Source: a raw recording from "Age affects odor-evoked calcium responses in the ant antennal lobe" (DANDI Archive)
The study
The authors image calcium in the antennal lobe of living clonal raider ants (Ooceraea biroi) at about two weeks (nurse-like) or two months (forager-like), giving five general odorants, two alarm pheromones or paraffin oil solvent, with odours at 3% or 48%, to ask whether odour coding differs with age.

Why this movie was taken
It is one trial of that collection, not chosen for what it shows. A 61-day-old clonal line B worker (ie1-DsRed, ObirOrco-QF2, 15xQUAS-GCaMP6s) received 48% 4-methyl-3-heptanone, an alarm pheromone, triggered from 2.4 to 7.4 s. GCaMP6s reports calcium in Orco-positive olfactory sensory axons in the glomeruli. Right antennal lobe; up is lateral, right is anterior. Top row: mean of 4 planes 25-70 µm deep; bottom row: mean of 4 planes 85-130 µm deep. Left: fluorescence, contrast set per row. Right: dF/F against the first 3 volumes (dark grey none, brighter a rise, black a fall). 40 two-photon volumes, 1.21 s apart, 0-47.18 s; 0.385 µm pixels. Only 8 of 33 planes are used, so other glomeruli are missed. Planes are aligned in x and y only; depth motion can cause flicker or mottling, and bleaching can cause slow dimming.

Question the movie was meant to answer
Does calcium in the sensory axons change around the odour presentation and, if so, where, when and in which direction?

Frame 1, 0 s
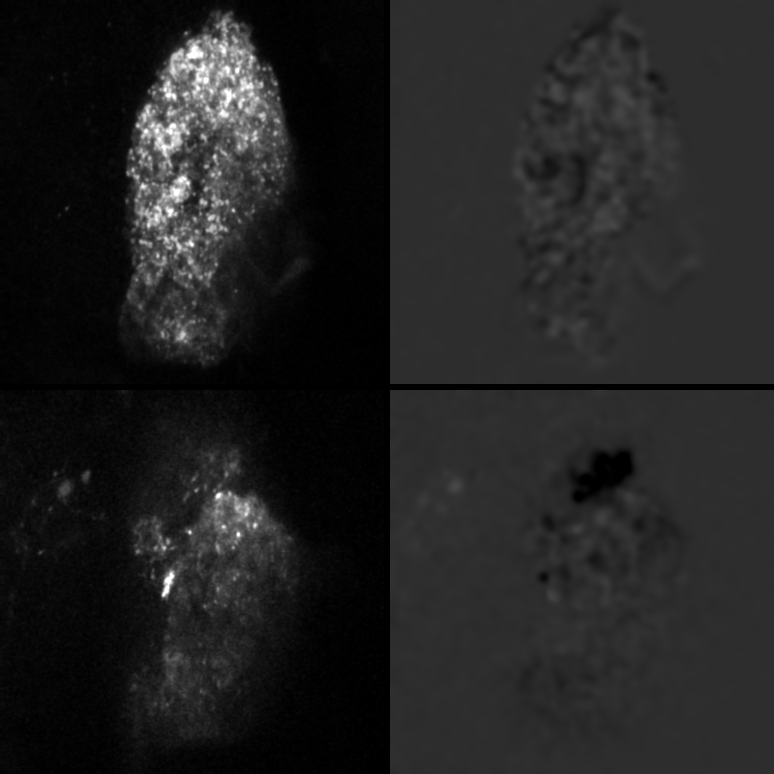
The antennal lobe is the ant's first olfactory relay. Olfactory sensory neurons in the antenna send axons here, and those sharing a receptor generally converge on one glomerulus, where they synapse onto projection neurons and local interneurons. Odorants open receptor channels built with the co-receptor Orco; spikes then invade the axon terminals, calcium enters and drives transmitter release, and GCaMP6s brightens. The experiment asks which terminals an alarm pheromone recruits in an old, forager-age worker. In earlier work on this species, alarm pheromones activated only a few of the roughly 500 glomeruli.

No odour has been triggered yet. Resting GCaMP6s already outlines the densely packed, punctate terminals of the superficial lobe, while the deeper neuropil is dimmer, and most of both depths sits near baseline with only fine mottling. The exception is a compact, lobed patch at the lateral end of the deep planes, which is about 20% below the reference. Because the reference averages the first three volumes, this does not show inhibition; it means only that the patch is dimmer now than in the next two volumes. Depth motion is the likeliest reason, since these sparse puncta also brighten and dim in a trial where this ant was given ethanol. Spontaneous activity remains an alternative.

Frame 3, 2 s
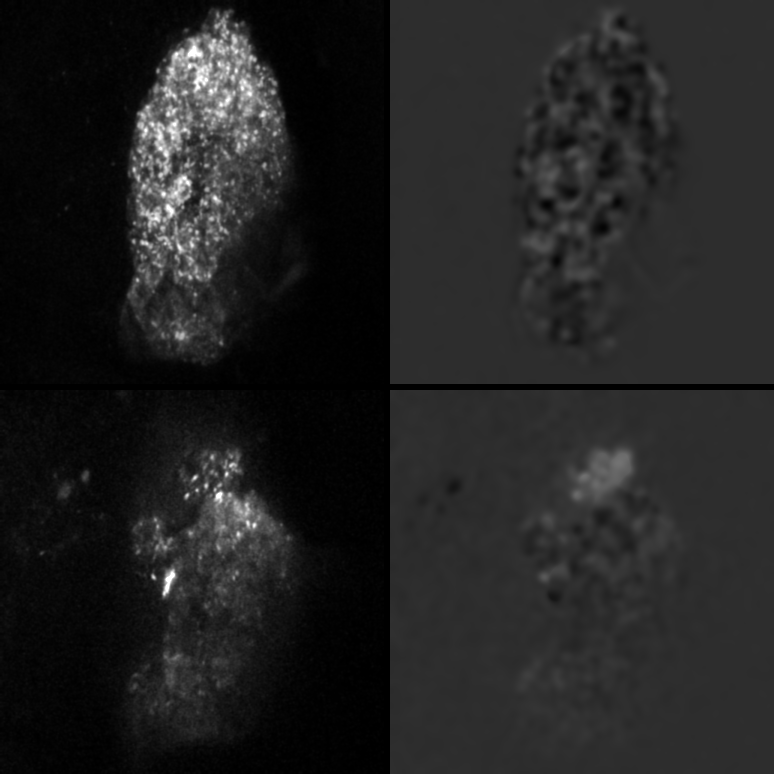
The bright puncta of the lateral deep patch enter the imaged planes more fully, probably through a shift of the brain in depth, while no glomerulus yet shows a clear response to the pheromone. Between the first and third volumes the patch goes from about 20% below the reference, through near zero, to about 24% above it, with the larger step as the odour is triggered. The same puncta brighten in place within a glomerulus-like outline, as calcium entry would also look.

However, the first step falls before the trigger, and neighbouring tissue moves with the patch: the strip along the deep lobe's posterior-lateral edge and the anterior rim each gain nearly 20 percentage points over the same two steps. In a second trial of this ant with the same pheromone, the patch stays close to its reference at this time.

Elsewhere the superficial lobe's mottling strengthens into a fine mixture of rises and falls, which suits small movements of its bright puncta and not recruitment of their axons.

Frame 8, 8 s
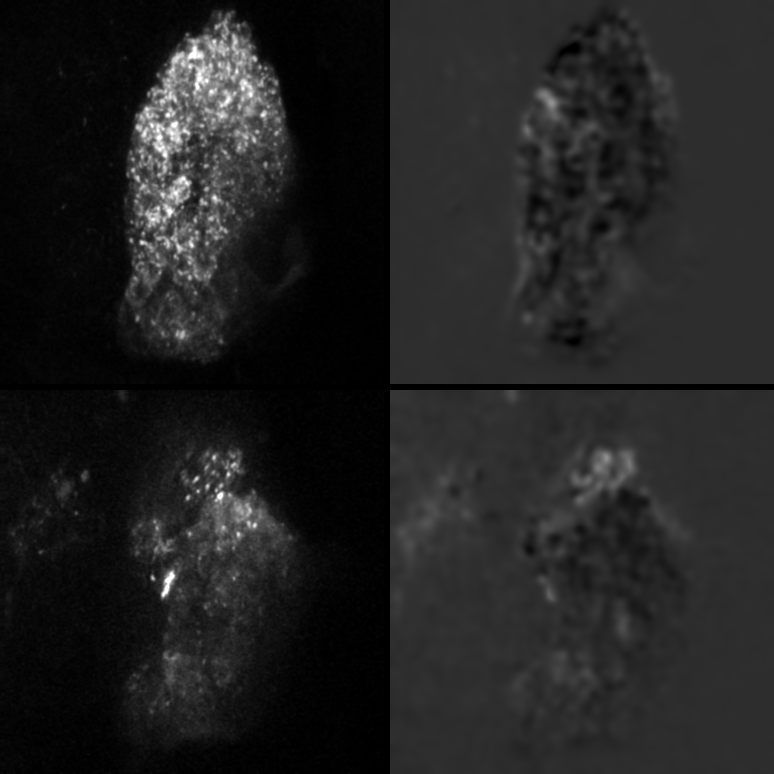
The alarm pheromone begins to recruit a few sensory terminals only at about 8 s, five to six seconds after the trigger. A small spot in the anterior deep lobe, flat through 7 s, rises by about a third relative to its surroundings within one volume, and small spots at the superficial lobe's anteromedial margin, in its medial part and at its posteromedial margin rise in the same volume. In a second pheromone trial of this ant the same four places brighten at about the same time, and with ethanol they do not, so odour-driven calcium entry is the best reading. The delay probably includes the odour's travel to the antenna. A posterior-lateral superficial spot also brightens, but it did not repeat in the second trial.

The lateral deep patch follows a different course: about 55% above the reference at 4-5 s, then near 20% from 6 to 8 s. The superficial lobe's mottling is strongest at 4-5 s and nearly vanishes at 6 s, in step with the patch, so the brain probably shifted and returned. This is weak evidence for spiking in the patch. The faint puncta posterior to the lobe, first visible at 5 s, may likewise have moved into the planes.

The slight darkening in both depths is better explained by motion, perhaps with bleaching, than by widespread inhibition.

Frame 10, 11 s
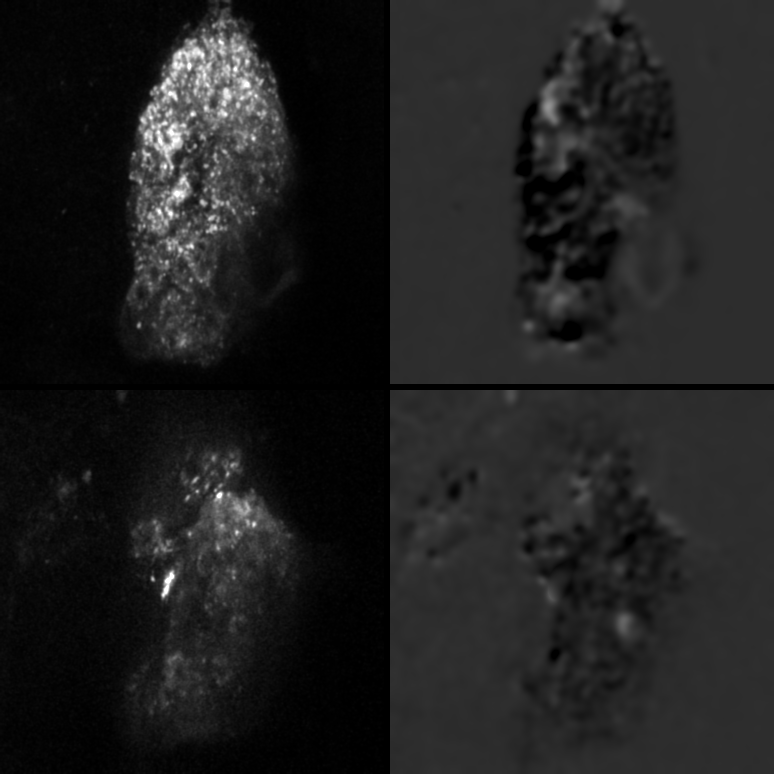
The sensory terminals of the anterior deep spot load with more calcium as the pheromone response develops. Their signal climbs from about a third to roughly 75% above the surrounding neuropil between 8 and 11 s, after the scheduled odour offset, and fine bright puncta appear there in the raw fluorescence. The superficial anteromedial, medial and posteromedial spots climb with it. Because the same places rise at the same time in this ant's second pheromone trial, tissue drifting into the planes is a poor explanation. Odour lingering at the antenna could keep the receptor neurons firing after the valve closes.

The lateral deep patch weakens at 10 s and lies close to the reference at 11 s, leaving scattered rises and falls among its puncta. Calcium clearance could contribute, but the brain is moving.

At 11 s the superficial lobe abruptly shows deep losses across its posterior and central parts. Inhibition could lower resting calcium, but the posterior margin retracts, the puncta rearrange and a faint ring of displaced tissue appears anteriorly, so motion is likelier. The puncta posterior to the lobe also fade, supporting their earlier reading as motion.

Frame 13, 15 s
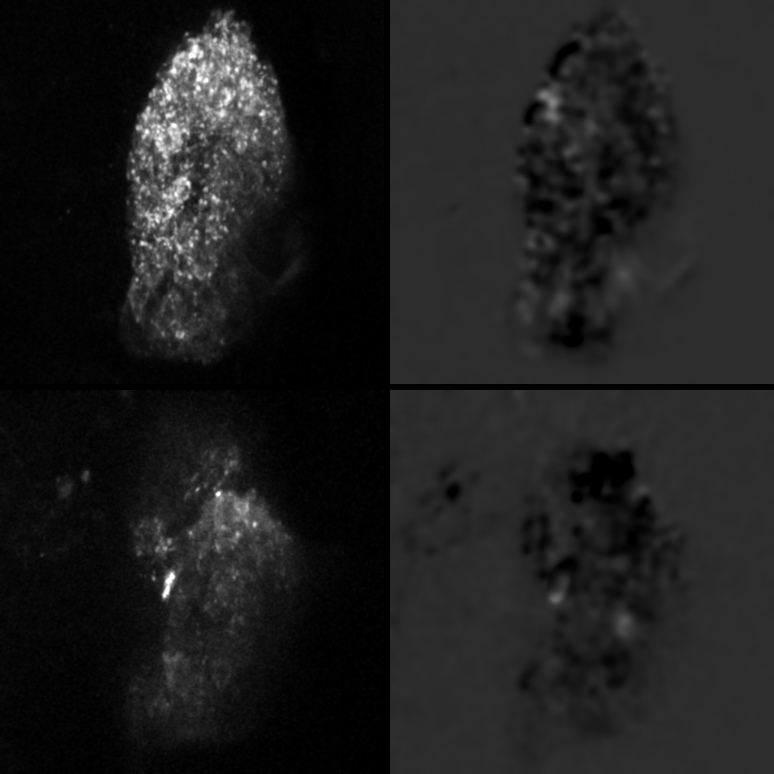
The anterior deep terminals keep their raised calcium through another abrupt brain shift. Their signal dips a little, from about 70% to 55% above the surrounding neuropil, as the tissue moves, and the superficial anteromedial and medial spots hold near 55-60%. A response that survives a large displacement in both depths is better explained by calcium retained in particular glomeruli than by tissue sliding through the planes. In another ant, antennal lobe output neurons can also stay active beyond a brief odour pulse (PMC2841603).

The lateral deep patch stays near the reference from 11 to 13 s, then drops to about 25% below it in a single volume by 15 s, with dimmer puncta and a dark patch resembling the first volume. This is too abrupt for calcium clearance alone. The superficial lobe's deep losses lift in the same volume and its posterior margin moves back out, so the patch's bright puncta were probably carried partly out of the imaged planes. This strengthens the motion reading of those losses and gives no reason to invoke inhibition.

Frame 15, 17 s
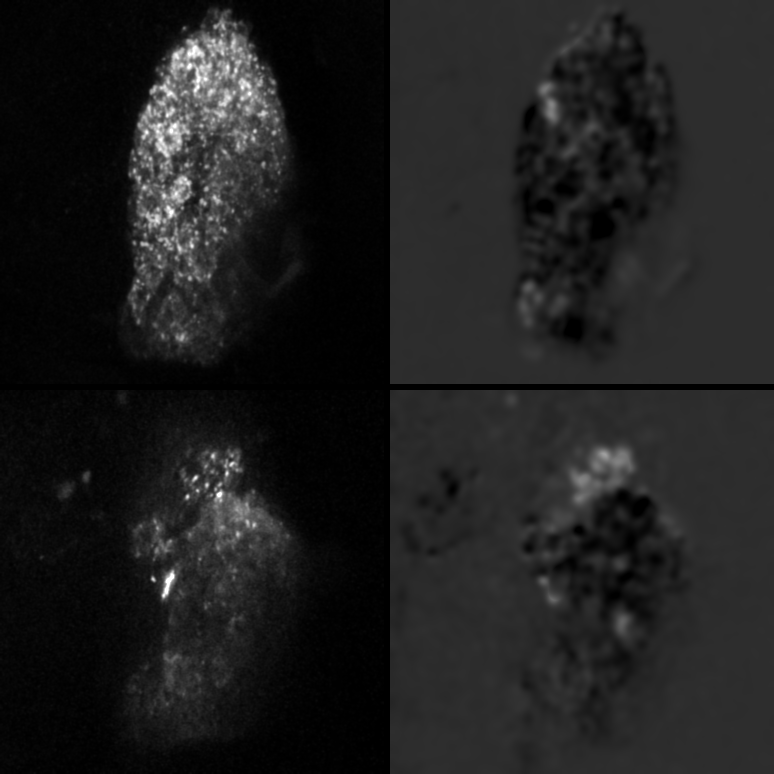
The anterior deep terminals hold their raised calcium about 9 s after scheduled odour offset, again at 70-80% above the surrounding neuropil, while the rest of the lobe moves around them. Prolonged firing, odour lingering at the antenna and slow GCaMP6s decay could all help sustain this plateau.

The lateral deep patch meanwhile swings from about 25% below the reference at 15 s to 16% above it in one volume and reaches 26% at 17 s, with puncta brightening within the same outline. A renewed spike burst could do this, but depth motion is likelier: the posterior-lateral strip and the anterior rim of the deep lobe jump upward by a similar amount in the same volume, the neuropil just beneath the patch darkens, and the superficial lobe's mottling rearranges. The anterior deep spot gives no comparable upward jump away from its plateau.

This swing resembles the patch's initial rise but has no new trigger, which further separates the patch from the pheromone response.

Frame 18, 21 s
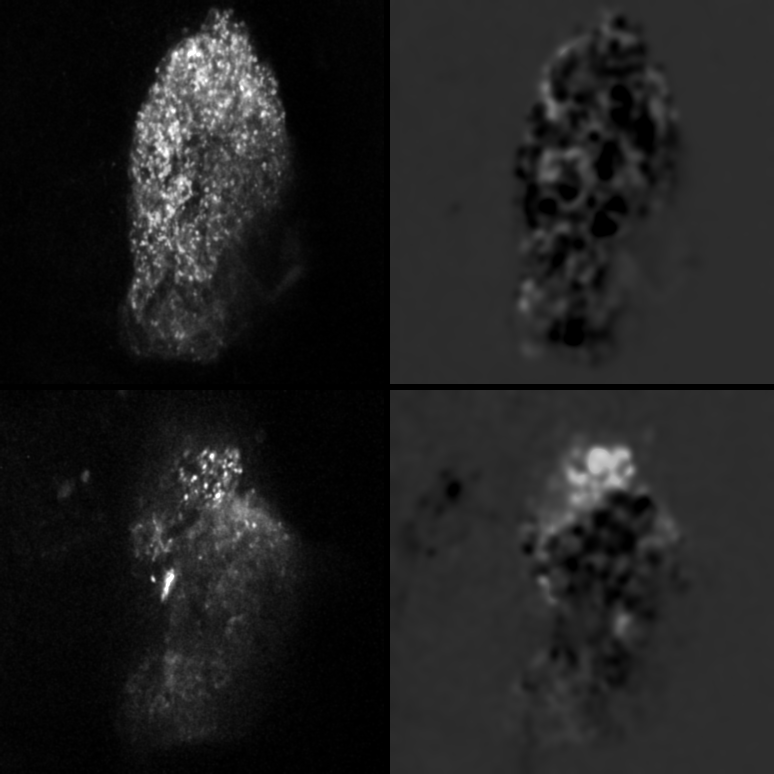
The anterior deep terminals remain at the height of their response 12-14 s after scheduled offset, at roughly 70-80% above the surrounding neuropil, so calcium in this glomerulus outlasts the pulse by far. The posteromedial superficial spot stays raised too. The medial superficial spot is already weakening, so the recruited receptor neurons probably adapt, or clear calcium, at different rates.

The lateral deep patch dips slightly at 18 s, then climbs to about 60% above the reference through 19 and 21 s, most in a smooth, rounded subregion that may be one glomerulus. Sustained spiking could load these terminals, but displacement is likelier: the superficial lobe's mottling softens at 18 s as the patch dips and sharpens again as it rises, and the posterior-lateral strip and anterior rim climb with it. A depth shift could bring more of the bright puncta into the imaged planes and move the adjacent, still-dark deep neuropil out. Motion and calcium may both contribute.

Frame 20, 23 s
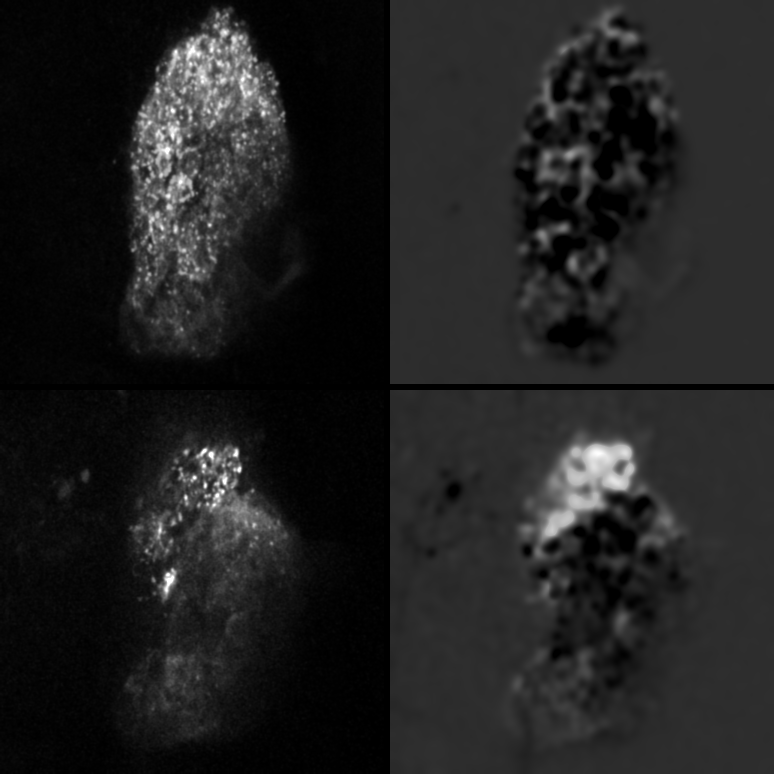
The brain probably shifts strongly in depth, and the anterior deep terminals keep most of their odour response through it. The lateral deep patch eases slightly at 22 s, then within one volume roughly doubles its gain over the reference, to about 107%. Its rounded core merges with brighter neighbours, and the strip along the posterior-lateral edge of the deep lobe, already raised, jumps from about 50% to 160%.

In that same volume the superficial lobe's losses deepen and spread, its bright puncta thin out, and the intensely bright streak at the deep lobe's posterior margin shortens. A shift in depth could carry terminal-rich tissue out of the superficial planes and into the deep ones, explaining opposite changes at both depths. Spontaneous activity could still add calcium within the patch, yet some 15 s after scheduled offset this is poor evidence of a pheromone response.

The anterior deep spot dims only slightly, to about 75% above its surroundings, so it does not follow the displacement that dominates the patch.

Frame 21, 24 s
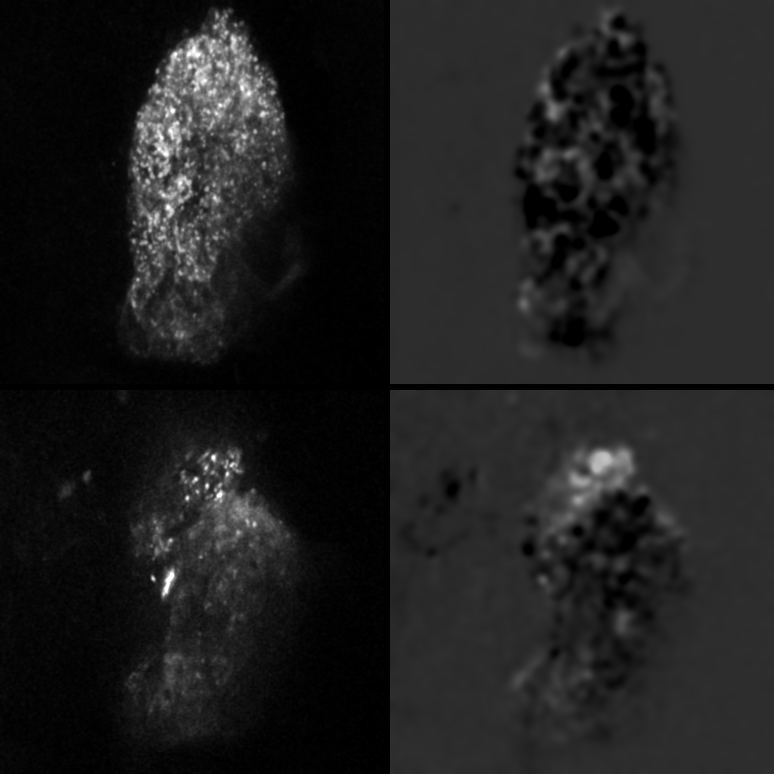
The lateral deep patch loses much of its raised signal within one volume, from about 107% to 41% above the reference, most likely because the displaced tissue has partly moved back. The strip along the posterior-lateral edge of the deep lobe falls in step, from about 160% to 60%, close to its level two volumes earlier, and the bright streak at the posterior margin lengthens again. Brief firing could also end here, but GCaMP6s usually decays over a second or more, so a gain that comes and goes this fast across several terminals is better explained by motion.

The return is incomplete: the superficial lobe's losses rearrange rather than clear, and the deep neuropil beside the patch stays dark.

The patch's rounded core dims less than its surroundings and is again distinct, perhaps because it is better placed in the imaged planes. The anterior deep glomerulus barely registers the return, holding at about two-thirds above the surrounding neuropil nearly 17 s after scheduled offset. Its steadiness suits calcium held within its own axons.

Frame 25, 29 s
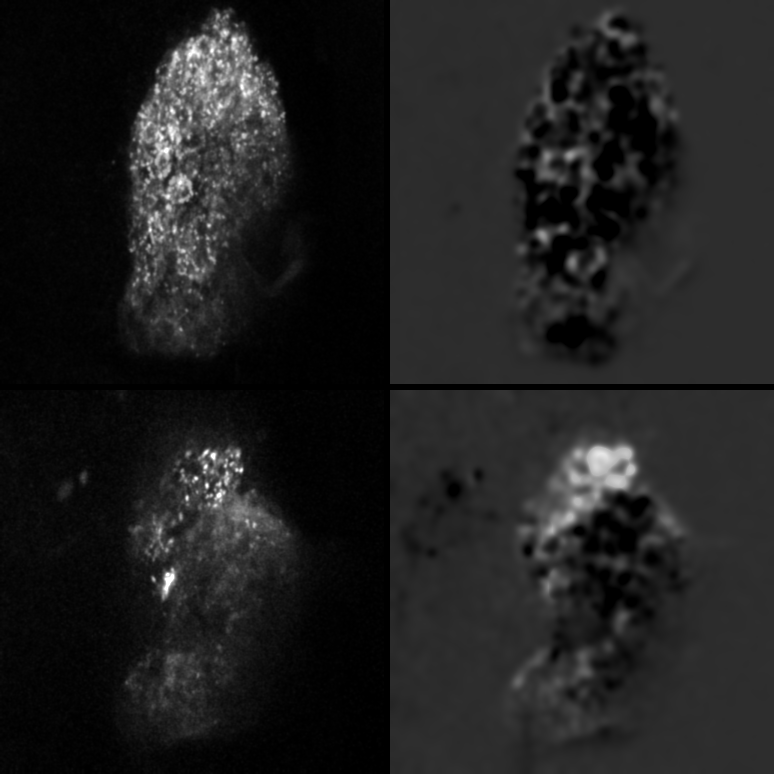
The anterior deep glomerulus still holds raised calcium more than 20 s after scheduled odour offset, at about 65-70% above the surrounding neuropil, although its raw brightness is easing as the tissue around it dims. The superficial medial spot has returned close to its starting level, so the pheromone's effect is ending at different times in different terminals.

The lateral deep patch climbs again over about 5 s, from 41% to 80% above the reference. Its rounded core expands and joins its anterior neighbour, while smaller glomerulus-like compartments around them brighten in turn. Renewed spiking could load these terminals gradually, but slow depth drift is likelier. The posterior-lateral strip climbs with the patch, doubling by 29 s, a fainter rim brightens along the anterior edge, and the neuropil between them stays strongly negative, as expected if the deep planes now cut a different section of the lobe.

Superficial losses do not track the climb exactly: they deepen at 25 s, ease at 27 s and deepen again by 29 s, with a glomerulus-like ring flickering alongside. Quick shifts therefore ride on the slower drift, and some calcium in the patch remains possible.

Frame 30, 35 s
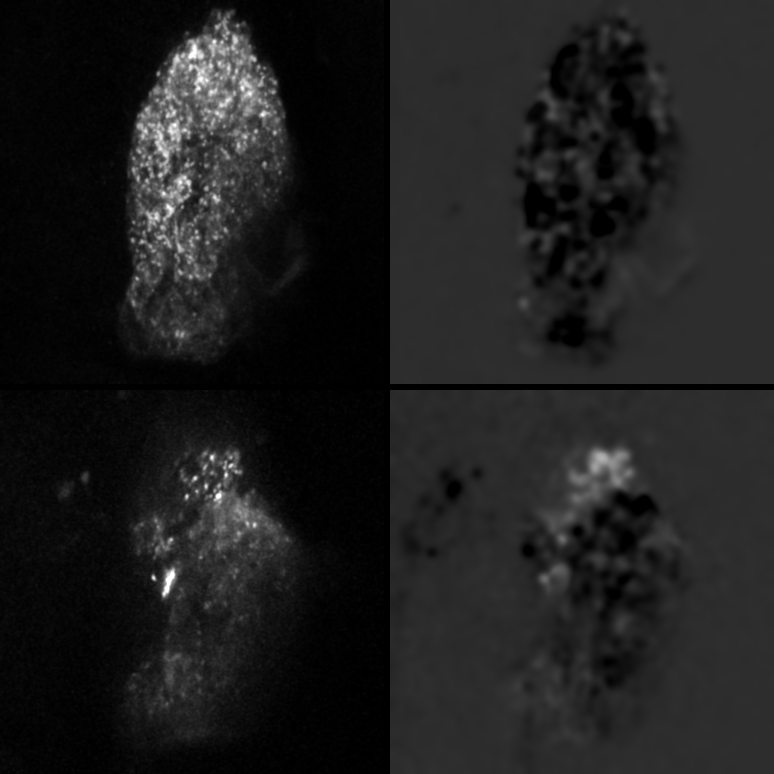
The lateral deep patch stops gaining signal and, after a dip and a recovery, loses much of it, with displacement probably contributing most. It slips slightly at 30 s, weakens at 31 s, peaks by 33 s at about 96% above the reference, then falls through 34 s to 30% by 35 s, its solid core breaking into strands around separate puncta.

Falling calcium as firing ends could contribute to the final drop. However, the posterior-lateral strip and the anterior rim fade with the patch at 31 s, return at 33 s and fade again, although they would be expected to belong to different glomeruli. Meanwhile the superficial losses ease overall toward 35 s, and puncta reappear at that lobe's medial end. Tissue moving partly back toward its reference depth explains both.

The anterior deep glomerulus now declines along its own, slower course. Its excess over the surrounding neuropil slips from about 60% at 30-31 s to 40% at 35 s, so calcium is probably being cleared there as the receptor neurons stop firing, nearly 28 s after scheduled offset.

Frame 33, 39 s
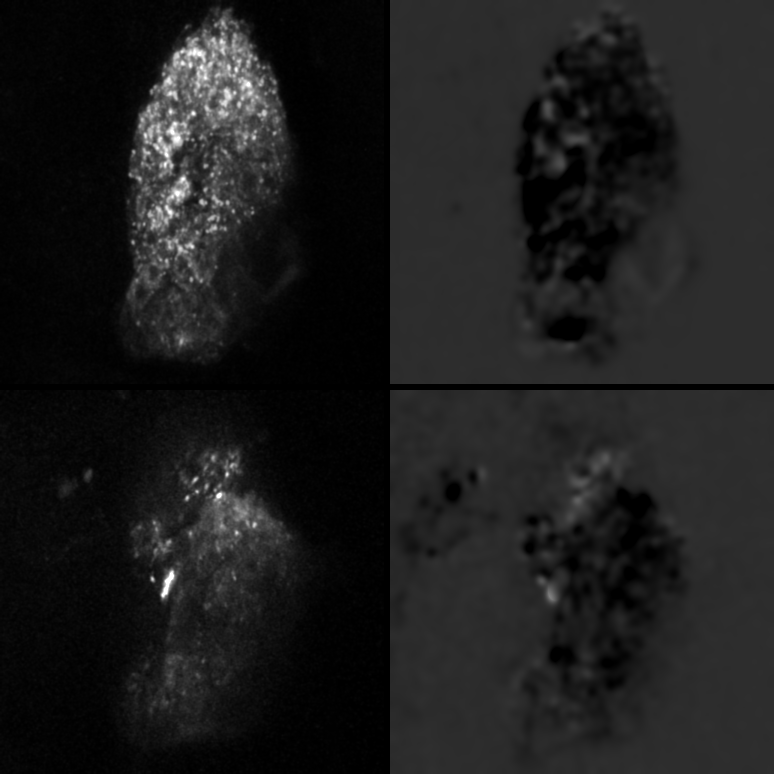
The anterior deep terminals have lost most of their odour response. Their raw fluorescence is back at or below its starting level, and they stand only 20-30% above the surrounding, dimmer neuropil, as expected when receptor firing has ended and pumps are clearing terminal calcium. The remaining excess may be slow recovery or unequal bleaching.

The lateral deep patch also loses most of its remaining signal, quickly by 36 s and then slowly to about the reference. Calcium clearance could contribute, because the superficial lobe's pattern of losses barely changes during the fast step. However, the posterior-lateral strip weakens and the neuropil just beneath the patch darkens in the same step, so a shift confined to deeper tissue remains likely. The patch's remaining thin arcs beside small losses also suggest displaced puncta.

At 39 s the superficial lobe's losses deepen abruptly along its posterior side and through its centre, and faint displaced tissue outlines a ring anteriorly. This recalls the 11 s disturbance, when the patch also sat near the reference, so the brain is probably revisiting a similar position, not inhibiting these axons.

